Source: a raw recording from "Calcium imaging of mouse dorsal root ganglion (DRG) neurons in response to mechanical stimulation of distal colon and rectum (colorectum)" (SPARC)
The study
The authors remove mouse colorectum with its spinal nerves and dorsal root ganglia (DRGs, T12 to S1), keep them connected in warm Krebs solution, and image sensory neurons while stimulating the colorectum mechanically or chemically, to characterize colorectal afferents and map which DRGs they occupy.

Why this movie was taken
It is one of many recordings across ganglia, stimuli and mice, not selected for its content. It shows the L1 DRG of mouse 20201009 (saline group; sex not given) during graded colorectal distension (15 to 60 mmHg, from the file name). VGLUT2 neurons express GCaMP6f, brighter when calcium rises. Widefield; "Lyr1" is probably a focal layer. Left: fluorescence, reduced in size. Right: same field, aligned, showing local rise over baseline relative to surroundings (black none, white 6%), lightly smoothed; whole-field changes are hidden, and movement, focus shifts or debris can light it up. Rings or crescents there during shifts are probably dust. Only a small share of neurons serve the colon. 175 frames, one in 7 of 1225, so brief events can be missed. No time stamps (complete recordings last about 30 to 35 s), stimulus onset or scale.

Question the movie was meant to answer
Do any neurons in this ganglion change calcium during colorectal distension, and if so which, when and how?

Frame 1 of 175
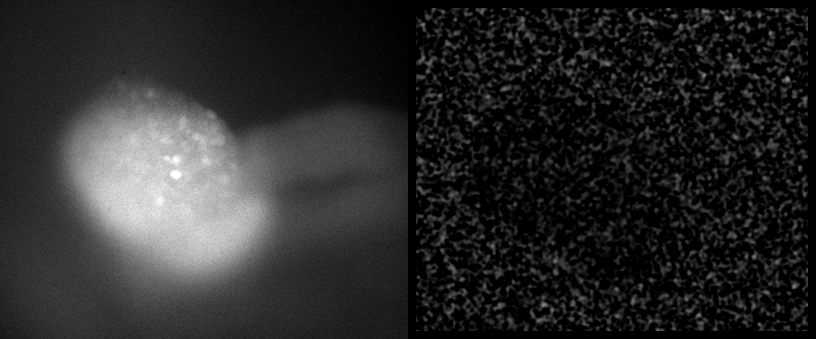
The L1 dorsal root ganglion houses the cell bodies of sensory neurons whose axons run out to the body and in to the spinal cord, and a small share of them probably serve the colorectum. In these afferents, stretch of the gut wall is known to open mechanically gated channels at the endings and trigger spikes. As spikes reach the soma, which sits on a side branch of the axon, voltage-gated channels admit calcium, and GCaMP6f in VGLUT2 neurons brightens. Graded distension therefore asks which somata are driven by the gut, at what pressure, and whether they fire briefly or for as long as the stretch lasts.

For now the ganglion looks quiet. Individual somata stand out on the flank near the attached nerve or root, while the rest of the ganglion is a diffuse glow, probably from neurons out of focus, so responders there could be missed. A few central somata are much brighter than their neighbours, which could mean more GCaMP6f, higher resting calcium or an unhealthy cell; brightness alone does not show firing. The change map holds only fine noise, inside and outside the ganglion alike, with no soma-shaped rise, so no neuron is detectably above baseline yet.

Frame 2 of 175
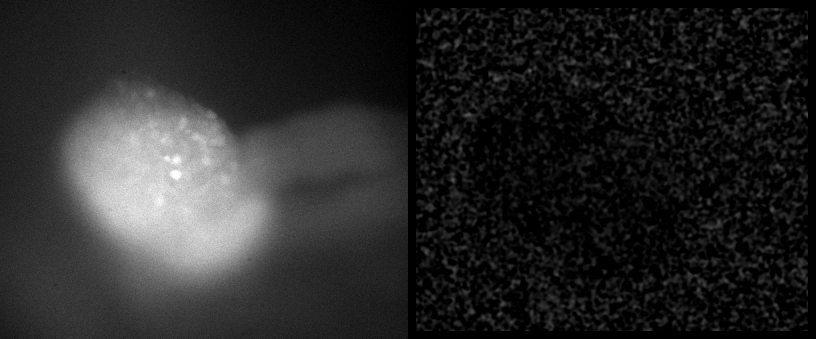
The ganglion's neurons stay at rest over this interval, about a fifth of a second if the recording ran the usual 30 to 35 s. No soma rises above its baseline: the change map still holds only unstructured grain, somewhat fainter than before, and none of it matches the resolved cells on the flank near the nerve or the very bright central ones. The fading grain is measurement noise, not calcium falling, because it weakens in the empty bath as well as over the ganglion.

The bright central somata look equally bright in both frames, which fits steady indicator content or steady resting calcium better than a burst of firing, although two frames cannot rule out slow activity. The silence probably means the colorectum is not yet stretched enough to drive the visible afferents, or that none of these cells serves it; with stimulus onset unmarked, the two cannot be told apart.

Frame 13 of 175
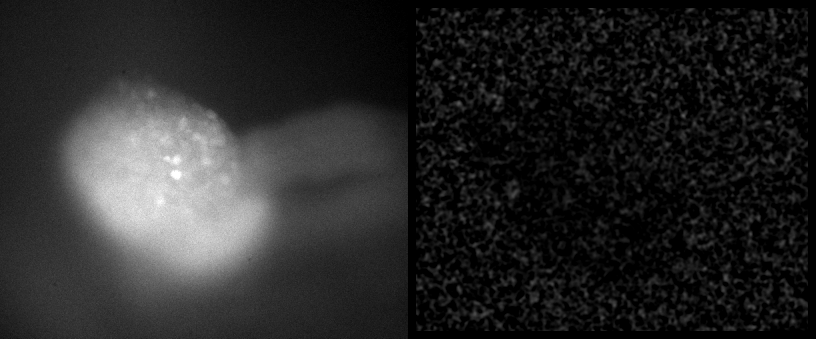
One neuron probably begins to fire in the diffuse part of the ganglion, toward the edge away from the nerve. About a second into the recording, assuming the usual length, its calcium rises at a roughly soma-sized spot, and it stays raised at the same place for the next second or more. The rise is only about 1% of the local fluorescence, so it looks barely brighter than the grain, but averaged over the soma it exceeds quiet parts of the ganglion in almost every frame. Persistence at one site makes noise unlikely, and the tissue moves by far less than a soma's width. The blurred spot fits a cell below the focal plane, whose true calcium change would be larger than the diluted signal suggests.

The other neurons remain silent. The resolved somata near the nerve hold their brightness; sustained firing in them should have shown, because GCaMP6f takes a substantial fraction of a second to fade after a burst, though single spikes could go undetected. The brightest central cell is at the display's ceiling, so its constant brightness says nothing about firing. With stimulus onset unmarked, the active neuron could be a gut afferent at low pressure or a spontaneously firing cell.

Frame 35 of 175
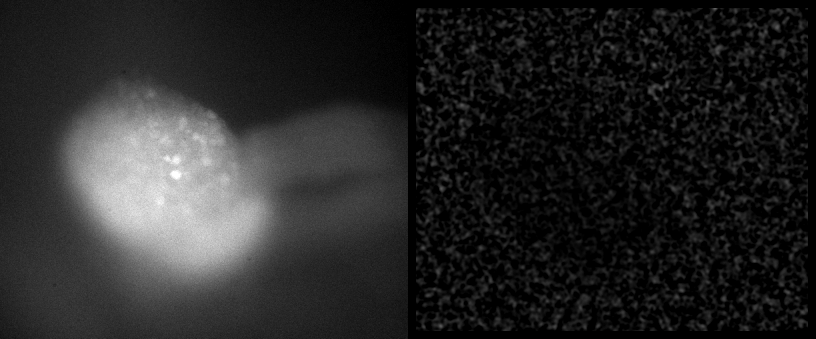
The neuron in the diffuse part of the ganglion, away from the nerve, probably fires a burst lasting several seconds and then stops. Its calcium climbs to two peaks about a second apart, the second and larger reaching roughly 2% above local baseline. It falls quickly after that peak, lingers weakly for about a second and returns to baseline. From its first rise to its loss the event lasts about 4 seconds (assuming the usual recording length). The separate peaks fit repeated groups of spikes, each admitting calcium before the soma has cleared the last. The spot is wider than an in-focus soma, as expected for a deeper cell, and out-of-focus light probably dilutes its rise. The ganglion barely moves meanwhile, so movement is a poor explanation.

Whether gut stretch drove it is unknown. An afferent answering a first, low pressure step, an afferent that adapts over seconds and a spontaneously firing cell would look alike. The resolved somata near the nerve stay at baseline, so no broader recruitment is visible over these four seconds or so.

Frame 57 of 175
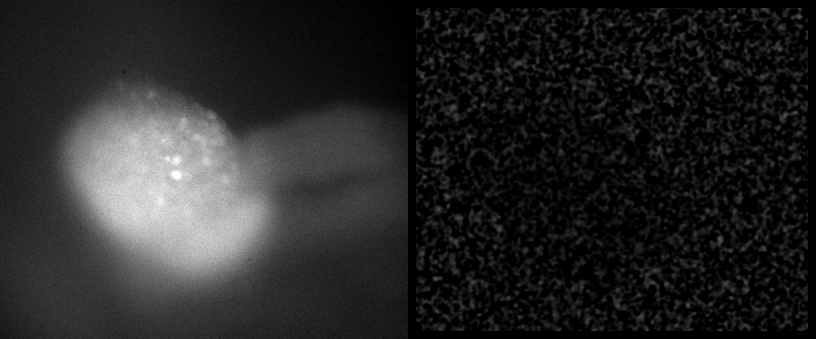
The ganglion's neurons stay silent for roughly another four seconds, taking the recording to about a third of its usual length. No soma-sized rise holds in one place: the specks in the change map shift from moment to moment and are as common over the empty bath as over tissue. The resolved somata near the nerve keep their brightness.

The diffuse-region neuron that probably fired earlier does not detectably light up again. If gut stretch drove it, pressure rising in steps should have kept it firing or brought it back, unless it adapts within seconds; a spontaneous burst explains its lasting silence just as well.

If the colorectum is already being stretched, the pressure is probably below threshold for the other visible cells, or few of them serve the gut. If distension has not begun, this is simply resting behaviour. Isolated spikes and weak signals from deep somata could still escape detection.

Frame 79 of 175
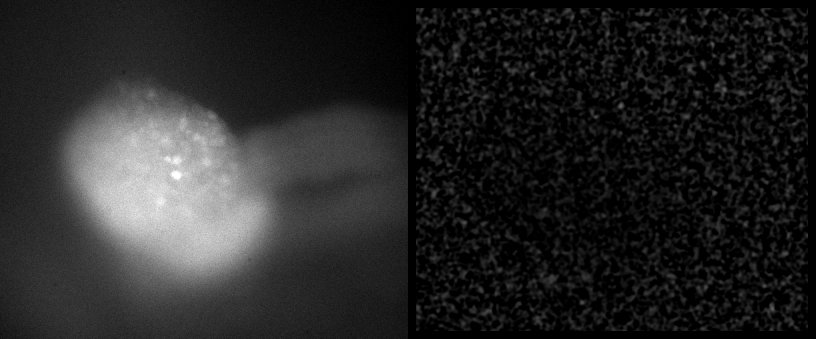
The ganglion's neurons remain at baseline for roughly another four seconds, to nearly halfway through the recording. The resolved somata near the nerve and the bright central cells hold steady, and no soma-sized rise persists at one site. A speck at the nerve-side edge of the ganglion in the latest map is no stronger than one over the empty bath, so it is not evidence of firing. The diffuse-region neuron that probably fired earlier has still not detectably repeated.

The longer silence argues against sustained, strong firing in the in-focus cells. If the gut is already stretched, they probably serve other targets or have thresholds above the current pressure; without a marked onset, the ganglion may also simply not have been challenged yet. The grain is somewhat finer and fainter over the bright tissue than over the bath, so a clear rise in a resolved soma should stand out, while weak firing in deep cells could still be missed.

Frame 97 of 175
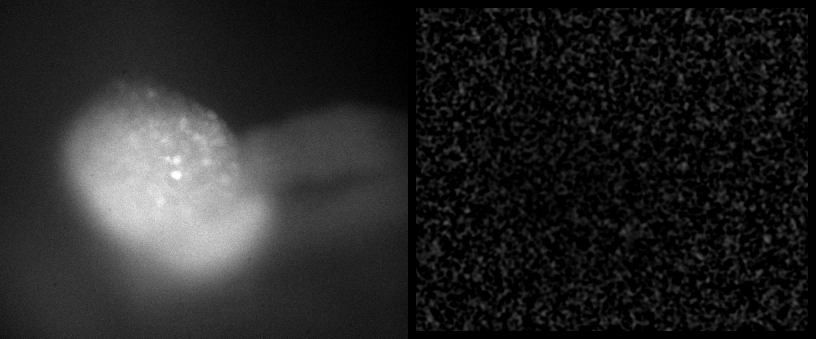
A second out-of-focus neuron has probably begun to fire, in the diffuse part of the ganglion toward the nerve and well away from the site of the early event. Its calcium starts to climb just past the middle of the recording, about one and a half to two seconds before the latest frame (assuming the usual length), and by now averages nearly 1% above its earlier level. A soma-sized patch is only just distinguishable in any single map, but its average over these frames exceeds every quiet site in the ganglion, so chance grain is a poor explanation. The climb is gradual, as expected if repeated spikes add calcium faster than the soma clears it, and no tissue jump accompanies its onset.

The resolved somata hold their brightness, and the neuron that fired early in the recording does not detectably repeat. Only one more cell has therefore joined in. Stretch crossing the threshold of a single afferent would produce this, and the sparse colorectal innervation of the ganglion would keep such responders rare, but spontaneous firing could start in the same way.

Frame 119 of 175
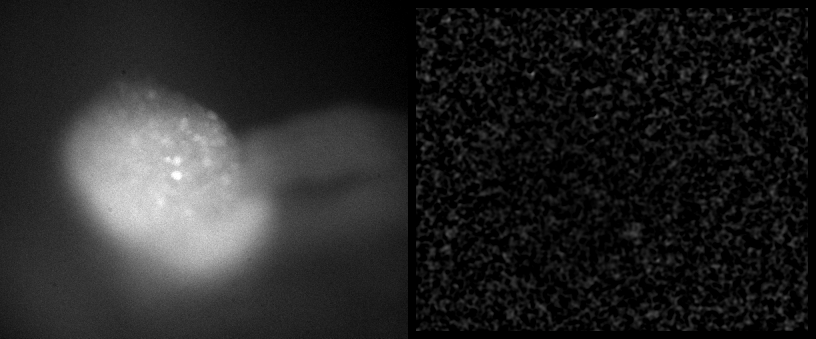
The out-of-focus neuron toward the nerve probably fires throughout these four seconds or so. Its calcium reaches a plateau of about 1.2 to 1.5% above its earlier level within the first second and stays there. Small fluctuations ride on the plateau, some of them no larger than the frame-to-frame noise. A held rise of this kind fits ongoing spiking that admits calcium about as fast as the soma clears it, unlike the early event elsewhere, which ended after about four seconds. An afferent that adapts slowly to a maintained stretch would behave like this, and so would a cell that has started to fire spontaneously.

The ganglion makes one small jump partway through, about a tenth of a soma's width, which lights pinpoint dust specks in the change map. The neuron's rise began before that jump and keeps the same level after it, so movement does not account for it.

In the last second a second, fainter and broader patch appears on the rim away from the nerve, beside the in-focus somata; it could be another deep neuron starting to fire, but it is still weak. The resolved somata stay at baseline.

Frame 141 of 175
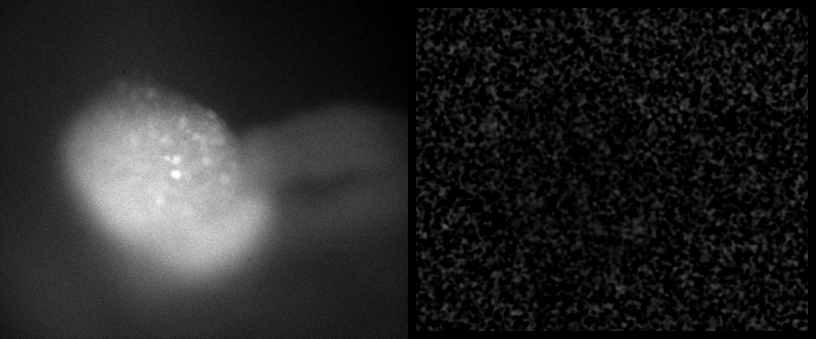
A third neuron has probably joined, on the rim away from the nerve, beside the in-focus somata. Its calcium strengthens over this interval to about 1% above its earlier level and stays raised, fluctuating around that level. It is not the cell that fired early in the recording: the two sites lie several soma diameters apart, and the early site stays at baseline. The new patch is more than twice as wide as an in-focus soma, so it could be one deep neuron blurred by scattered light or a few neighbours.

The neuron toward the nerve keeps its rise for these four seconds or so, with a brief sag and recovery. Two cells that begin at different times and then hold their activity are what successive stretch thresholds could produce. Their onsets are roughly five seconds apart, close to the 5-second pressure steps used by a published colorectal distension protocol (PMC6513768), but without a pressure record that match is only suggestive.

A tissue jump of about a tenth of a soma's width comes midway, after both rises are established. The rim signal is the more exposed to slow focus drift, because brightness falls off steeply there. The resolved somata stay at baseline.

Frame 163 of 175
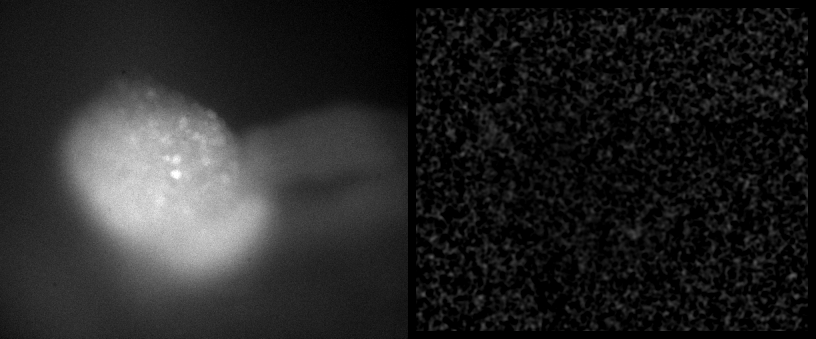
Two out-of-focus sites probably keep firing for roughly another four seconds, with no new cell joining them. The neuron toward the nerve holds a rise of about 1.1 to 1.4%, strongest near the end of the interval, and the broader patch on the rim away from the nerve holds somewhat under 1%. Such plateaus fit continued spiking that admits calcium about as fast as each soma clears it.

The small fluctuations on the two plateaus do not follow each other, so nothing beyond their shared persistence points to a common drive, and rocking of the whole ganglion, which should move both signals together or in opposition, is a weak explanation for them. Slow focus drift could still contribute to the rim signal.

Neither cell climbs steadily, as an afferent encoding rising pressure might. A response that has levelled off, a constant pressure and steady spontaneous firing would all give this flat course. The resolved somata remain at baseline, so activity is confined to a few deep cells.

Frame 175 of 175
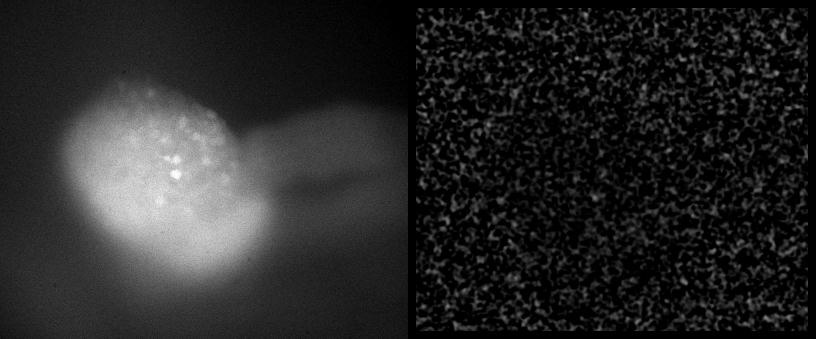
Two deep sites are probably still firing when the recording ends. In the last two seconds or so (assuming the usual length), the neuron toward the nerve stays about 1% above its earlier level and the patch on the rim away from the nerve is as bright as at any time. Their small fluctuations differ in timing, which fits two separate sources, though so few frames cannot prove it. In the very last map stronger grain hides both patches from the eye, over bath and tissue alike, but the average over the rim site is still clearly raised and that of the neuron toward the nerve probably so; their firing therefore does not visibly stop.

The resolved somata stay at baseline, so they probably serve other targets or were not driven hard enough. The brightest central cell sits at the display's ceiling and cannot be judged from its brightness. The two late rises began one after the other in the second half and persisted, as afferents recruited at successive pressures could do, but no recovery is seen and stimulus timing is unmarked, so they remain candidates for distension responses and could equally be spontaneous activity.

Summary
The L1 ganglion holds sensory cell bodies, a few of which probably serve the colorectum. Gut stretch is known to trigger spikes at such afferents' endings; when spikes reach the soma, calcium enters and GCaMP6f brightens. Here the resolved somata near the nerve stayed at baseline, while three out-of-focus sites rose by about 1 to 2%. Assuming a 30 to 35 s recording, the first neuron, in diffuse tissue away from the nerve, fired from about 1 to 5 s (frames 6 to 26), with two peaks near frames 14 and 19, and then stayed quiet. From about 16 s (frame 88) a second neuron, toward the nerve, climbed over two to three seconds to a plateau that lasted to the end. From about 21 s (frame 114) a third, broader site, on the rim away from the nerve, rose and also stayed up to the end. It is not the early cell. The late plateaus fit sustained spiking.

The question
Yes, a few deep neurons probably change calcium, but the movie cannot show that distension caused it. The first event (frames 6 to 26) is a burst of about four seconds that does not return, so it does not follow rising pressure. The other two (frames 88 and 114 onward) are sustained rises starting one after the other in the second half. High-threshold colorectal afferents, which respond only at the higher pressure steps (PMC6513768), could do this; so could spontaneous firing. Each rise exceeds nearly all quiet sites in the ganglion and none begins with a tissue jump, though slow focus drift could add to the rim signal. No resolved neuron responds: a rise of about 1.5% lasting a second would have been detected in those cells, except the brightest central one, which is at the display's ceiling. Single spikes, deeper cells and whole-field changes could be missed.

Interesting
1. The neuron toward the nerve also rises in another recording of this ganglion at a different focus (20201009_L1_Lyr2_distend1), there during the first two seconds or so and not later. This makes it very probably a real neuron, but its activity falls at a different point in each recording, which argues against a fixed response to pressure. Repeating distension with a logged pressure trace, and recording without any stimulus, would decide.

2. The two late sites start roughly five seconds apart, close to the 5-second steps of a published distension protocol (PMC6513768). They could be afferents with different thresholds. Confidence is low, because step timing here is unknown and the rim site is broad enough to be several cells. Refocusing on them and adding a calcium-independent reference dye would separate firing from focus drift.

3. In that second recording, two other neurons show strong, repeated rises in its later part, yet their positions stay quiet here. They may be out of focus in this movie, or fire only in some trials. Imaging both depths during the same distension would show whether the ganglion's silence here is partly a matter of focus. Confidence is high for the difference and low for its cause.

